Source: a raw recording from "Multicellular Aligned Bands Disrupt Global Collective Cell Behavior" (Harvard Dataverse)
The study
The authors confine primary pig aortic valve interstitial cells to small printed collagen islands on soft gels and examine how the cells behave as a group. Three separate experiments are archived: untreated islands imaged daily, time-lapses, and daily-imaged islands with calcium depleted from 24 or 48 h after seeding.

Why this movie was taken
It is one island of the 48 h calcium-depletion group. Cells (type inferred from the paper) sit on a circular collagen island, nominally 400 µm across, on ~20 kPa polyacrylamide gel. EDTA (1 mM), which binds calcium and so can weaken calcium-dependent cell-cell adhesion, was present from 48 h after seeding to the end; addition is inferred to come just after frame 1. Grey: 20x phase contrast, no fluorescent marker; 0.70 µm per pixel, field 694 µm. Only three frames, at one stage position: culture day 2 (0.0 h), day 3 (23.2 h) and day 4 (46.9 h). Single cells cannot be followed between frames. Focus, contrast and position vary between visits; frames were binned 2x2, background-flattened and not registered. No untreated island is shown alongside.

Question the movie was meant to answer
How do cell coverage, shape and arrangement on the island compare before and during calcium depletion, if they differ at all?

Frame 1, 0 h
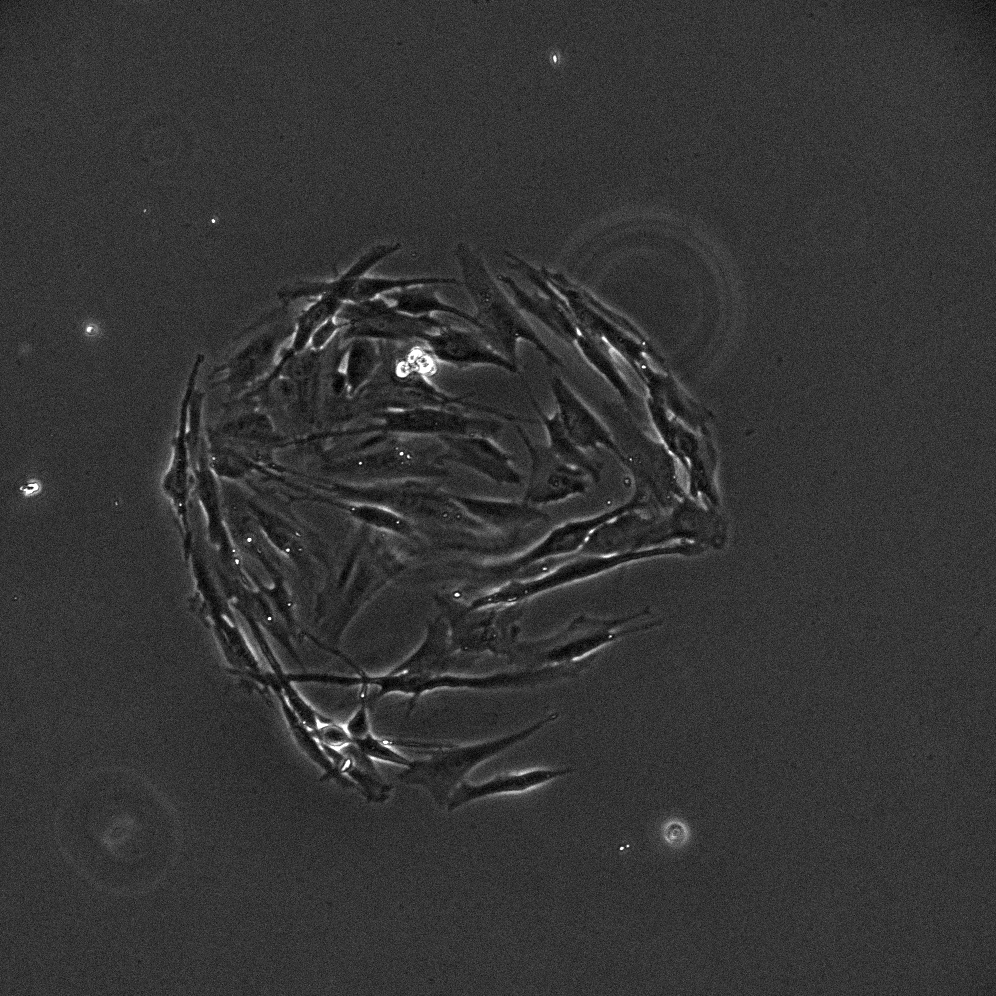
Valve interstitial cells are the fibroblast-like cells that maintain the collagen-rich matrix of the aortic valve leaflet, and the cells on this island are inferred to be those. In general, such cells grip collagen through integrins, pull on it with actomyosin, and can link to neighbours through cadherins, whose extracellular domains need calcium to stay rigid and bind. Printed collagen confines them here: cells spread within a roughly circular patch, while the surrounding gel carries no spread cells. EDTA, inferred to arrive just after this frame, tests how far the group's arrangement depends on calcium-dependent contacts. It is not a pure cadherin test, because integrins also need divalent cations.

At day 2, before depletion, the cells are well attached and mostly elongated, but the island is not confluent. Spindle-shaped cells lie in bundles along much of the rim, probably guided by the adhesive boundary, while broader, thinner cells spread inside with more mixed orientations. Long cells span open spaces, most clearly in the sparsely occupied sector, where they are probably held under tension between distant adhesions. Some cells touch or overlap, but phase contrast cannot show whether cadherin junctions join them. A small refractile cluster is probably rounded, loosely attached or dying cells.

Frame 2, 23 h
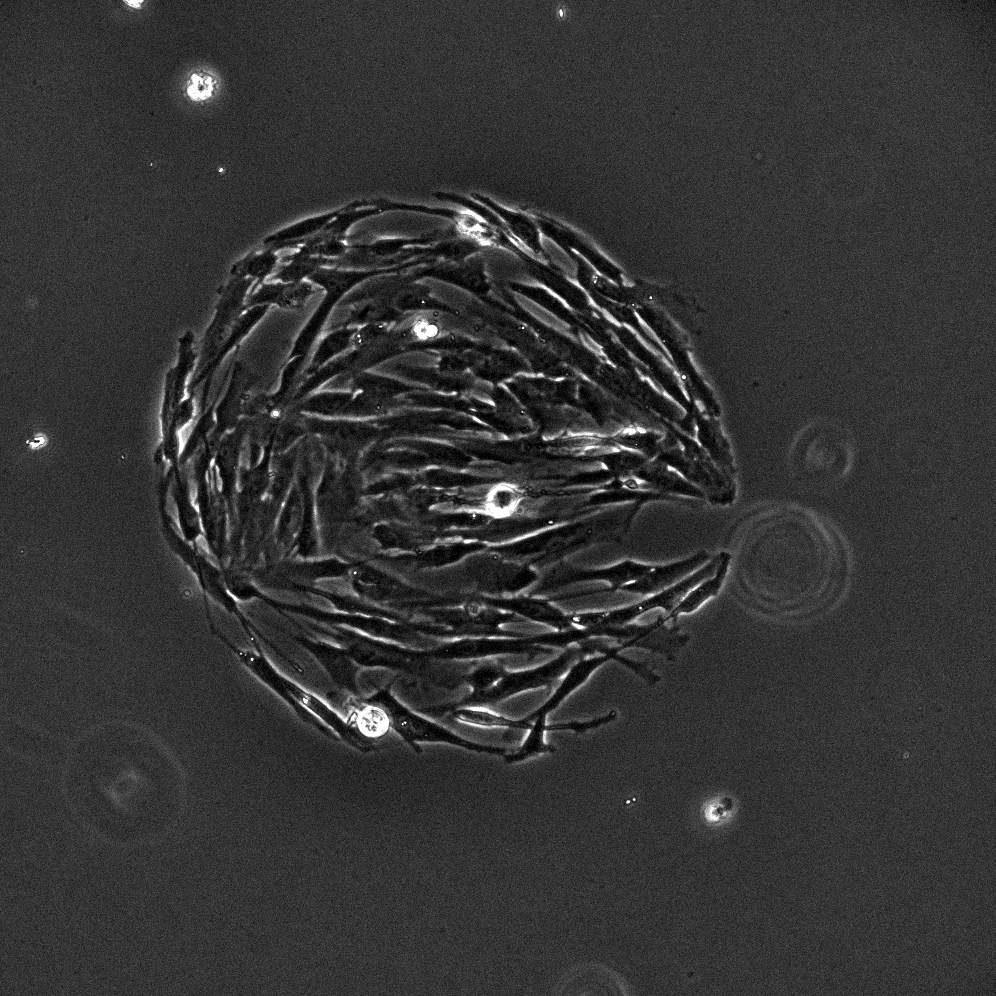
Through about a day of presumed calcium depletion, the cells neither detach en masse nor scatter; they occupy much more of the collagen, roughly from three-fifths to over four-fifths of it. Spindle cells now lie across much of the formerly sparse sector, leaving smaller slits and a rim wedge about 35 µm wide and 100 µm deep. Division probably supplied many of the extra cells, with migration also contributing, but daily snapshots cannot separate them.

Interior cells run more nearly parallel, most of them across the island, but near one side a patch lies almost perpendicular to them, so order is in domains. Narrowing is uncertain: cell boundaries are no closer together in the part that was already filled. Crowding and contact guidance could align cells without strong junctions; other confined fibroblasts keep rim-following alignment when EGTA weakens cadherin contacts (PMC8478414). Without an untreated island, the slits prove nothing about contacts. Integrin adhesion evidently still holds most cells; if the medium contains the usual ~1.8 mM calcium, 1 mM EDTA would leave much of it free. The few rounded, refractile cells could be dividing, detaching or dying.

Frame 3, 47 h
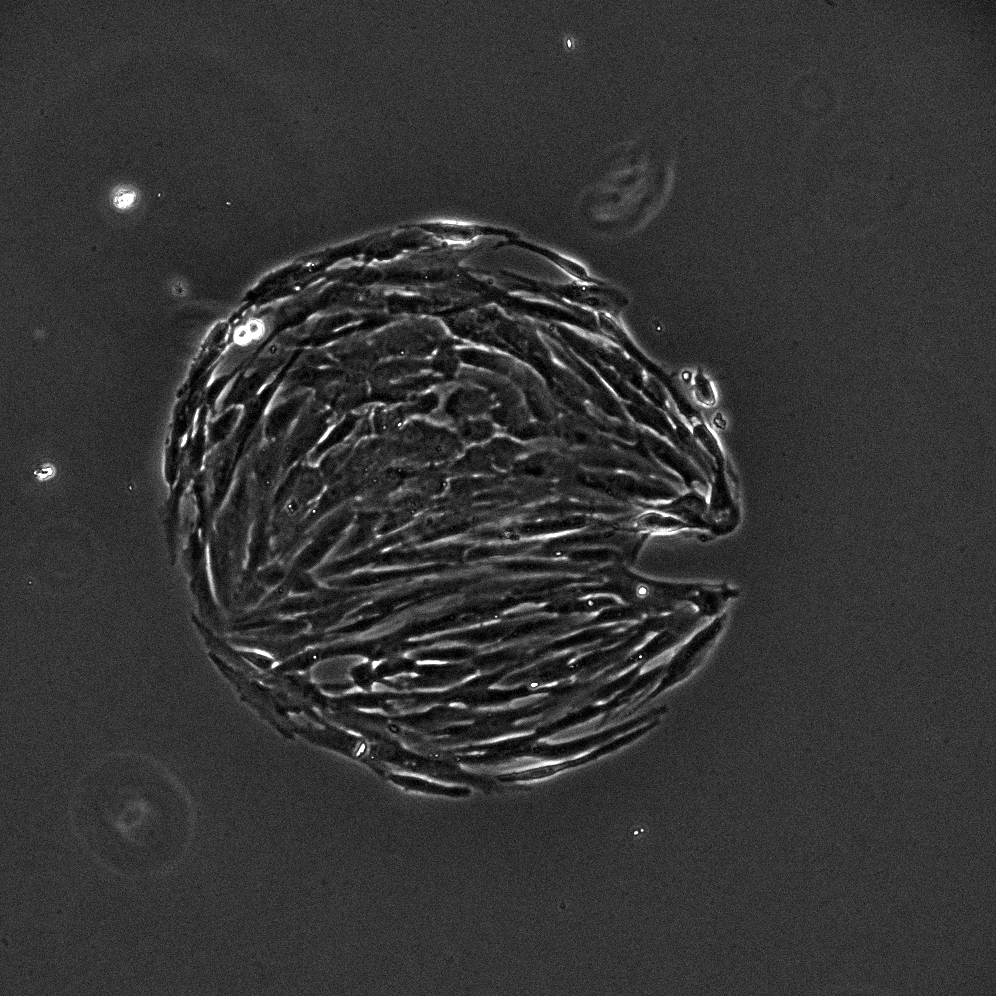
The cells have become a nearly confluent sheet after about two days of presumed calcium depletion, so the treatment has not stopped this group from filling its collagen. Spindle cells now pack the formerly sparse sector out to a rounded rim, most slits have closed, and the wedge has lost its narrow inner tail. What remains is a notch about 65-70 µm deep, on a patch that stayed bare at all three visits; most of its floor has barely moved in a day. A stable bare patch beside a filling sheet suggests collagen is missing or damaged there, although tension along the smooth, concave edge could also hold cells back.

Alignment is now regional. Long, tightly packed cells run across the island toward the notch more uniformly than a day ago, and the formerly perpendicular patch has tilted into a fan between them and the rim. Another interior region has lost alignment and holds broader cells with irregular borders. Crowding and contact guidance probably still drive the order. Proliferation probably supplied much of the added coverage; one refractile pair near the rim could be fresh daughters or dying cells. Close packing does not show that cadherin junctions survived, and without an untreated island, slowed or altered filling cannot be excluded.

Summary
Valve interstitial cells, the type inferred here, grip collagen through integrins, pull on it with actomyosin and can join neighbours through calcium-dependent cadherins. The collagen island confines them, so added cells must fill gaps, narrow or overlap. At 0 h (day 2), before the inferred EDTA addition, elongated cells lined much of the rim, while broader, mixed-orientation cells and open spaces occupied the interior and one sparse sector. By 23.2 h, cells had filled much of that sector and most interior cells ran across the island, with one nearly perpendicular patch, a rim wedge and smaller slits. By 46.9 h, they formed a nearly confluent sheet with a short notch. Long cells ran across one part of the island, rim cells followed its edge, and broader, less aligned cells occupied another interior region. Proliferation and migration probably supplied this filling, and crowding and contact guidance probably supplied much of the order. Integrin adhesion evidently persisted, but cadherin junctions were never visible.

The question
This movie answers it partly. Coverage rises from very roughly three-fifths of the island at 0 h to nearly nine-tenths at 23.2 h and about nine-tenths or more at 46.9 h, so most filling came in the first day. Interior cells become more parallel by 23.2 h; by 46.9 h alignment has strengthened in one region and weakened in another. General narrowing is not established. Rim alignment is similar in all three frames, so it does not first appear during treatment. No mass detachment or scattering is visible here. The outcome is not universal: two other islands of the 48 h group also stayed filled, but a third, already pulling away from parts of its rim before the inferred addition, drew into an arc and a clump a day later, and two islands treated from 24 h were sparser by day 4. The movie cannot show whether calcium depletion caused, slowed or altered any change, because growth time and treatment coincide, untreated islands are absent and free calcium and junctions were not measured.

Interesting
1. At 46.9 h, cell axes converge near the notch and near a rim site roughly opposite it, a pattern already present at 23.2 h. Spindle-shaped cells in small discs reproducibly form two orientation defects (PMC8767198), and this may be such a pair. Moderately sure of the convergence, unsure of its cause. Map orientation across many treated and untreated islands.

2. The notch occupies a patch left bare at all three visits, and most of its floor barely moved between 23.2 and 46.9 h while nearby gaps filled. Missing or damaged collagen is the likelier explanation, but tension along the smooth edge could also hold it open. Sure it persists, fairly unsure why. Label the collagen, then sever the edge with a laser or inhibit myosin and watch for recoil or relaxation.

3. Broad cells with irregular borders lie beside tightly packed spindles at 46.9 h, where alignment was stronger at 23.2 h; similar broad interior cells appear at the last visit in two other islands of the group. They could reflect local differences in tension, layering or phenotype. Fairly sure of the contrast, with low confidence in any cause. Use confocal stacks, α-smooth muscle actin and cadherin staining, and traction maps.

